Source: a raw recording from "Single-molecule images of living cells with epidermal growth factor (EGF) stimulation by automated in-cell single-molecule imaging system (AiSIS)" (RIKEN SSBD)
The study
An automated microscope films single molecules in living CHO-K1 (Chinese hamster ovary) cells, well by well, across a 96-well plate. In the group's paper on the system, serum-starved cells expressing human EGFR-GFP were found, focused and imaged automatically, and a robot added EGF (up to 60 nM) or mock solution.

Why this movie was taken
It is one of 33 available wells from a one-day series over the inner 60 wells, made to collect receptor movies across a plate. The well (B11) is inferred from the file name. Its EGF dose or mock treatment and the time since addition are unknown; no addition is recorded during filming. Grey is GFP-tagged EGF receptor in the basal membrane, seen by TIRF at 488 nm (label and optics inferred from the paper). A spot may be one receptor, a cluster or unresolved neighbours. One field, 37 µm across (0.072 µm per pixel); 100 consecutive frames 33 ms apart, 0 to 3.3 s. Images were scaled to 8 bits (brightest spots may be clipped; brightness not comparable between movies), lightly smoothed and shown at one fixed contrast, without time binning or photobleaching correction.

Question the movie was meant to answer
How are EGFR-GFP spots distributed at the basal membrane, and how do their positions and brightness behave over 3.3 s?

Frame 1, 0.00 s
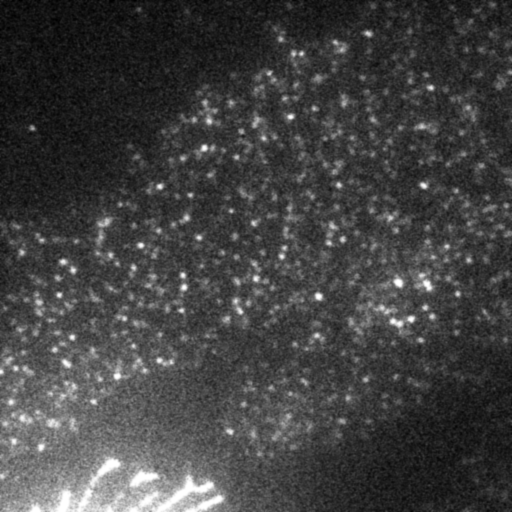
The ventral membranes of CHO-K1 cells carry human EGFR-GFP, a receptor tyrosine kinase that diffuses in the plasma membrane. From other work, these cells have little or no EGFR of their own. EGF binding favours receptor dimers whose kinases phosphorylate each other's tails; those tails recruit adaptors such as Grb2, and active receptors slow, cluster and enter endocytic pits. The movie tests how receptors are distributed, how far they move and whether their brightness changes over 3.3 s, too short to follow most of the downstream response.

At this moment the receptors are dispersed over the adherent membrane as hundreds of discrete spots, bounded by nearly empty, probably cell-free glass. Most spots are dim, and a minority are much brighter, including a loose group in one part of the membrane. These could be oligomers, endocytic assemblies, near-membrane vesicles or unresolved neighbours, so brightness alone cannot show EGF activation. Below them, a neighbouring cell appears to express far more receptor: its finger-like processes, probably filopodia or retraction fibres, are too bright to resolve spots, and its glow raises the background over the adjacent gap. A single frame says nothing yet about mobility.

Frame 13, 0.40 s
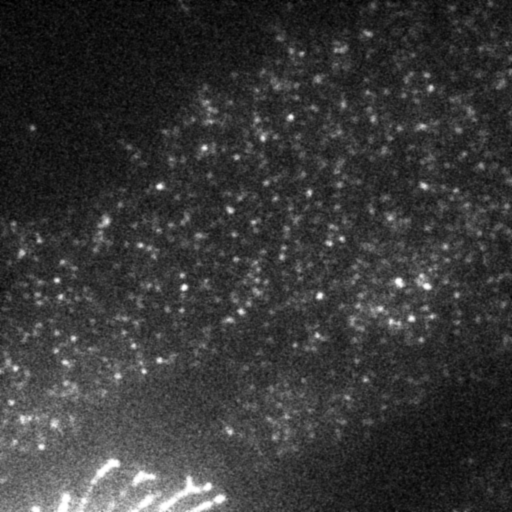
EGFR-GFP now shows a range of mobilities that grades with brightness. Of the 30 brightest spots, nine-tenths still have a spot within about 0.15 µm of where they began, including the two brightest in the loose group. Among dim spots only about a third do, well above the 5% or so expected by chance, so the dim pattern mostly rearranges but is not wholly mobile. In other CHO cells, freely diffusing EGFR-GFP moves at about 0.1 µm²/s, or roughly 0.4 µm in this time (PMC6650801). The persistent spots are therefore probably confined, perhaps by endocytic coats, the actin cortex or their own clustering. Crowding and blinking prevent secure identity matching of the dim spots. A lone spot on the bare glass also holds its place, arguing against stage drift.

Many spots fade across the cell, and the diffuse glow weakens too. Photobleaching is the likeliest main cause; internalization would hardly lower signal so broadly within 0.4 s. The neighbour's processes barely move. Confinement alone does not reveal whether EGF is bound: unliganded EGFR is confined too (PMC10170156).

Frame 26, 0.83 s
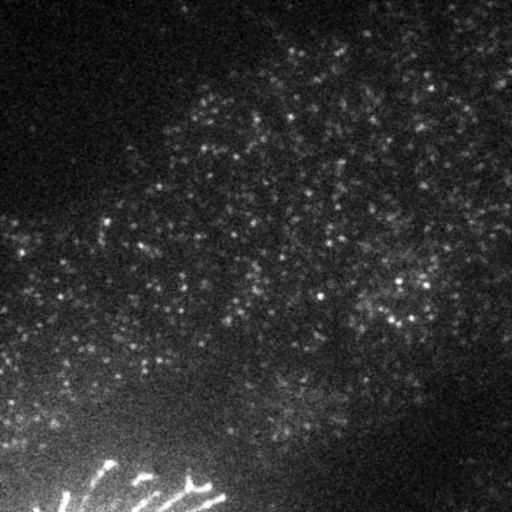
The receptors keep the same range from confined to rearranging spots, so confinement at many sites now lasts at least 0.8 s. The loose bright group and the solitary bright spot beside it stay put, while much of the dim pattern around them keeps reshuffling.

Individual signals are now being lost in place. Near the neighbouring cell, one spot holds its position to about 0.60 s, dims and is almost gone by 0.77 s; another disappears by about 0.53 s. Such quick losses fit GFP bleaching or blinking in spots with few fluorophores. The lone spot on the glass fades too, from about 0.70 s, where endocytosis is not possible, so fluorophore behaviour alone can extinguish a spot, whether by bleaching or by a dark state. Loss of a receptor by diffusion or internalization cannot be excluded on the cell. Spots that dim but persist, such as a bright one in the left half of the cell, probably hold several receptors.

The neighbour's processes show no clear extension or retraction.

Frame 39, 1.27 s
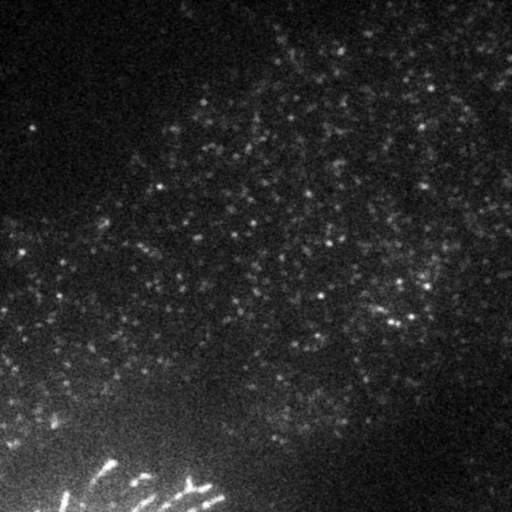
The confined EGFR-GFP assemblies now last through 1.27 s: the main members of the loose bright group, the solitary spot beside it and several spots elsewhere keep their positions while much of the dim receptor pattern keeps rearranging. This strengthens the case for trapping or clustering, but still does not distinguish EGF-bound receptors from unliganded ones held by coats or cortex.

Fluorescence continues to fall. A bright spot at the free cell edge keeps its place to about 1.1 s, then dims to a weak patch by 1.27 s, fitting loss of fluorophores, although departure of receptors is possible. The neighbour's glow also weakens, and its processes look more beaded as signal drops below clipping, suggesting uneven receptor density along them, with no clear extension or retraction.

The lone spot on glass is bright again from about 1.20 s at the same site after some 0.5 s in the dark, so that loss was reversible, probably blinking. Some single-spot losses on the cell may likewise be reversible.

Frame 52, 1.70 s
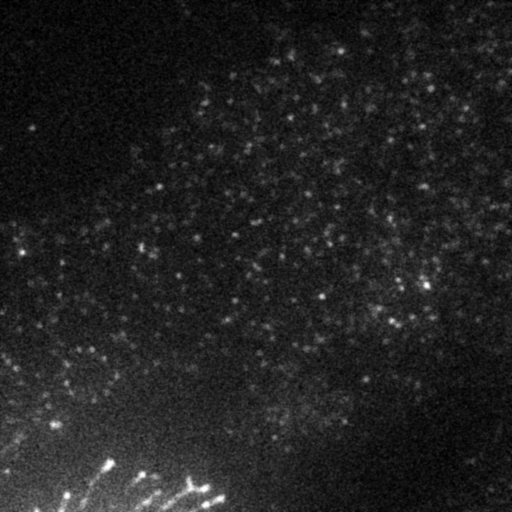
Confinement now extends to 1.70 s for several EGFR-GFP assemblies, including members of the loose bright group and the solitary spot beside it, while much of the dim receptor pattern keeps rearranging. Trapped sites still change brightness independently: a companion spot already present beside the brightest member brightens from about 1.40 s, peaks near 1.50 s and fades back by 1.70 s, just as the brightest member gains about a fifth. Their centres stay 0.6–0.8 µm apart throughout, so the two sites do not merge. Blinking within multi-receptor sites, small vertical movements of a vesicle or receptors arriving and leaving could explain the changes, and none of them shows dimerization or EGF binding.

Other members of the group dim in place by 1.40 s but persist, suggesting partial fluorophore loss from multi-receptor spots. The spot on the glass dims again without moving, consistent with blinking.

As the neighbour's signal falls, its processes show bright tips on fainter shafts. The tips probably hold more receptor-bearing membrane or lie closer to the glass; clipping had hidden this contrast. Their tips neither advance nor retract appreciably.

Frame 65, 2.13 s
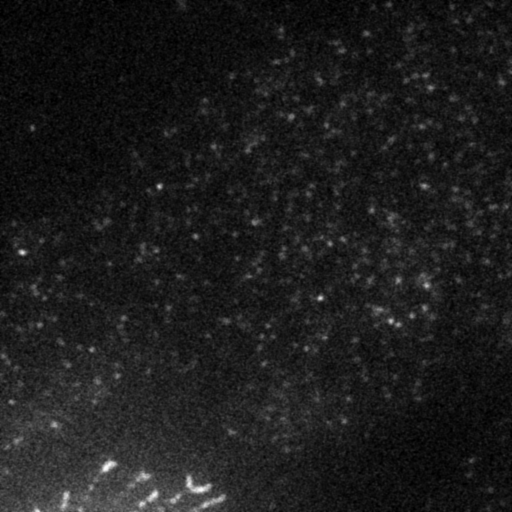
The brightest assembly and its companion remain separate trapped sites whose signals rise and fall out of step. The assembly dims at 1.87–1.93 s and recovers by 2.00 s, while the companion brightens to a peak at about 1.97 s, still about 0.65 µm away. Movement of one into the other is therefore unlikely; blinking, small vertical motion or receptor exchange fits better. The confined population still holds: another neighbouring pair, about 0.5 µm apart, stays side by side throughout, and the solitary spot shifts only about 0.1 µm, while the dim receptors keep rearranging. Such lasting separation suggests distinct trapping sites, perhaps separate coated pits or cortical compartments.

Assemblies lose signal at different speeds. One toward the free edge halves between about 1.67 and 1.80 s; another, near the cell's opposite margin, fades in place from about 1.93 s and is nearly gone by 2.13 s. Both fit bleaching or blinking, without excluding receptor departure.

The glass spot flashes at 1.93 s and dims again, consistent with blinking. The bright parts of the neighbour's process tips change shape slightly, from passive sway or from receptor signal redistributing along them, without clear elongation.

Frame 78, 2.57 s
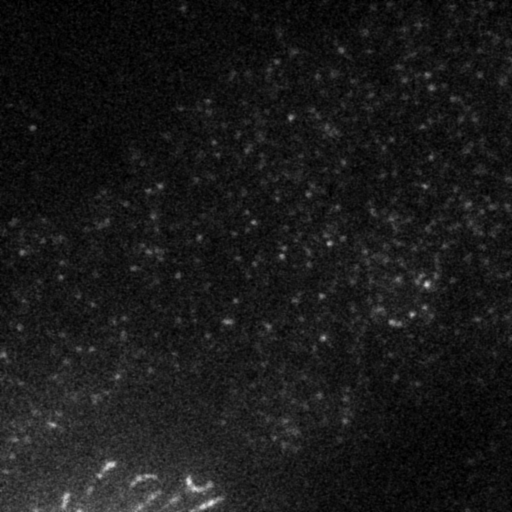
Confinement continues, and one receptor site on the cell now shows that signal loss can be reversible. The EGFR-GFP spot nearest the neighbouring cell brightens at 2.20 s, almost vanishes by 2.43 s, then returns within about 0.2 µm of the same place by 2.50 s. GFP blinking, or a small vesicle moving in depth through the evanescent field, fits better than permanent bleaching or completed internalization, although another receptor could have entered the site.

Other assemblies hold their places as they weaken. The solitary spot dims, and one far from the bright group, steady since the start, drops by about 40% at 2.17–2.23 s; both remain visible, suggesting partial fluorophore loss from multi-receptor sites. The pair about 0.5 µm apart fades and becomes harder to resolve, which does not establish fusion. The brightest assembly persists while the dim receptors keep rearranging.

One of the neighbour's processes is arched, with the same bent outline it has had since the start, so it is probably held in that shape, perhaps by contacts with the glass, and is not newly bending.

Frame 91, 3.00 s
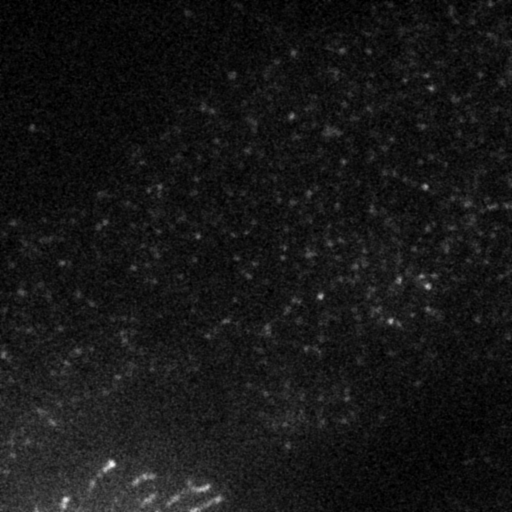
The confined EGFR-GFP sites now diverge: one long-lived site loses nearly all its signal while another gains. An assembly far from the bright group, traceable at one position since the start, falls further from about 2.8 s and is gone by 2.90 s. Its stepwise dimming in place fits bleaching of the last fluorophores, though release from the trap is possible. A dimmer spot about 3 µm from the solitary one flares at 2.57 s and is gone by 2.80 s; a faint pair appears 1.0–1.4 µm away by 2.87 s, but its identity cannot be linked. The solitary spot itself, at a low at 2.57 s, brightens by 2.70 s and stays bright without moving, which bleaching cannot explain; receptor arrival, blinking recovery or a vesicle nearing the glass could.

The close pair at the edge of the group resolves again by 2.63 s, so it had not fused; one partner then weakens. The brightest assembly remains confined.

One of the neighbour's hooked process tips looks straight at about 2.70–2.80 s and hooked again by about 2.93 s. Reversible flexing, or receptor signal shifting between its branches, fits better than growth.

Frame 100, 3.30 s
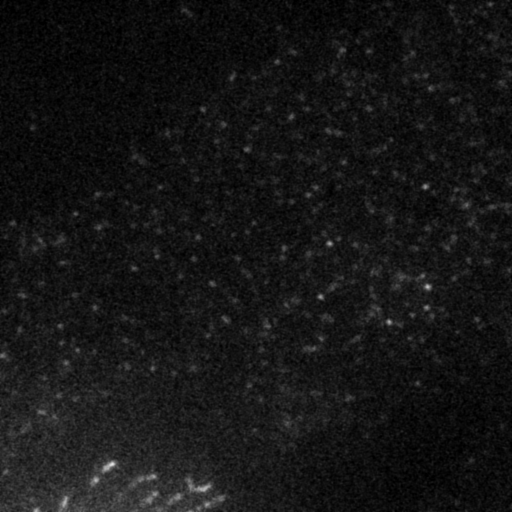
EGFR-GFP sites still gain and lose signal independently, while several remain trapped to the end at 3.30 s. About 4 µm from the brightest assembly, a site that was barely above its surroundings brightens weakly between about 3.0 and 3.1 s and then stays within about 0.1 µm. Receptor capture, recovery from a GFP dark state or a vesicle nearing the glass could explain this; bleaching could not. The solitary spot beside the group dims again by 3.07 s without moving and persists, which fits partial fluorophore loss or blinking in a multi-receptor site. One member of the group gives way to a diffuse patch by 3.27 s, perhaps because receptors dispersed or dimmed, but the brightest assembly holds its place.

The neighbour's farthest-reaching process appears as separate beads of receptor signal at 3.30 s, as it already did at 2.57 s, with its tip nearly stationary. Such beading that comes and goes points to uneven, shifting receptor signal or parts of the shaft leaving the evanescent field, rather than severing.

Across the movie, long-lived confined sites coexist with a rearranging dim population as fluorescence declines, but neither behaviour reveals whether EGF is bound.

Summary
EGFR is a receptor tyrosine kinase that diffuses in the plasma membrane. From other work, EGF binding favours dimers that phosphorylate each other's tails, recruit adaptors, slow down and enter coated pits. In this CHO-K1 cell, EGFR-GFP began at 0 s as hundreds of mostly dim spots over the basal membrane, with a few much brighter assemblies. By 0.40 s mobility graded with brightness: nine-tenths of the 30 brightest spots still had a signal within about 0.15 µm, against about a third of dim ones and some 5% expected by chance. Some sites, including the brightest assembly and the solitary spot beside its group, lasted to 3.30 s. Mean signal over the cell fell by about two-thirds, probably mainly by photobleaching, but individual sites also recovered or brightened (2.50, 2.70 and 3.0–3.1 s). The brightest assembly and its companion fluctuated out of step while staying 0.6–0.8 µm apart. The neighbour's processes became beaded and changed outline reversibly without clear growth.

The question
The movie answers this partly. Receptor spots are widespread but uneven in density and brightness. Long-lived confined sites, several drifting only 0.1–0.2 µm, sit among dim spots that mostly rearrange, too densely to link securely. Brightness declines overall, with dimming in place, disappearance, return and occasional gain. Adjacent frames share part of their signal, so steps cannot be timed more finely than about 0.07 s. The diffusion of the mobile receptors, receptor number per spot and the true confined fraction remain unmeasured. With dose and time since addition unknown and no unstimulated comparison here, the frames cannot show whether EGF is bound. In other CHO cells, EGF slowed mobile EGFR-GFP from 0.11 to 0.07 µm²/s while the immobile fraction stayed near 0.15 (PMC6650801), so the presence of held spots is not diagnostic.

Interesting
1. Brighter spots hold their places better, yet many dim ones are held too. Large assemblies may be more firmly trapped, or dim spots may simply bleach or blink out sooner (confident in the trend, low in the cause). Track EGFR bearing a photostable dye alongside clathrin, with and without EGF.

2. From 1.27 to 3.30 s the brightest assembly lost only about a fifth of its contrast, while most other long-lived sites lost more than half. Elsewhere, single EGFR molecules stayed immobile for only about a second and could escape coated pits (PMC4648588), so fresh receptors might replace bleached ones; a vesicle nearing the glass or chance is possible (moderate confidence in the difference, low in the cause). Bleach single assemblies and watch for recovery.

3. The neighbour's process tips outshine their shafts at 1.70 s. Receptors might accumulate there, or the tips may hold more membrane or sit closer to the glass (confident in the contrast, not the cause). Normalise to a membrane dye and measure height, with and without EGF.

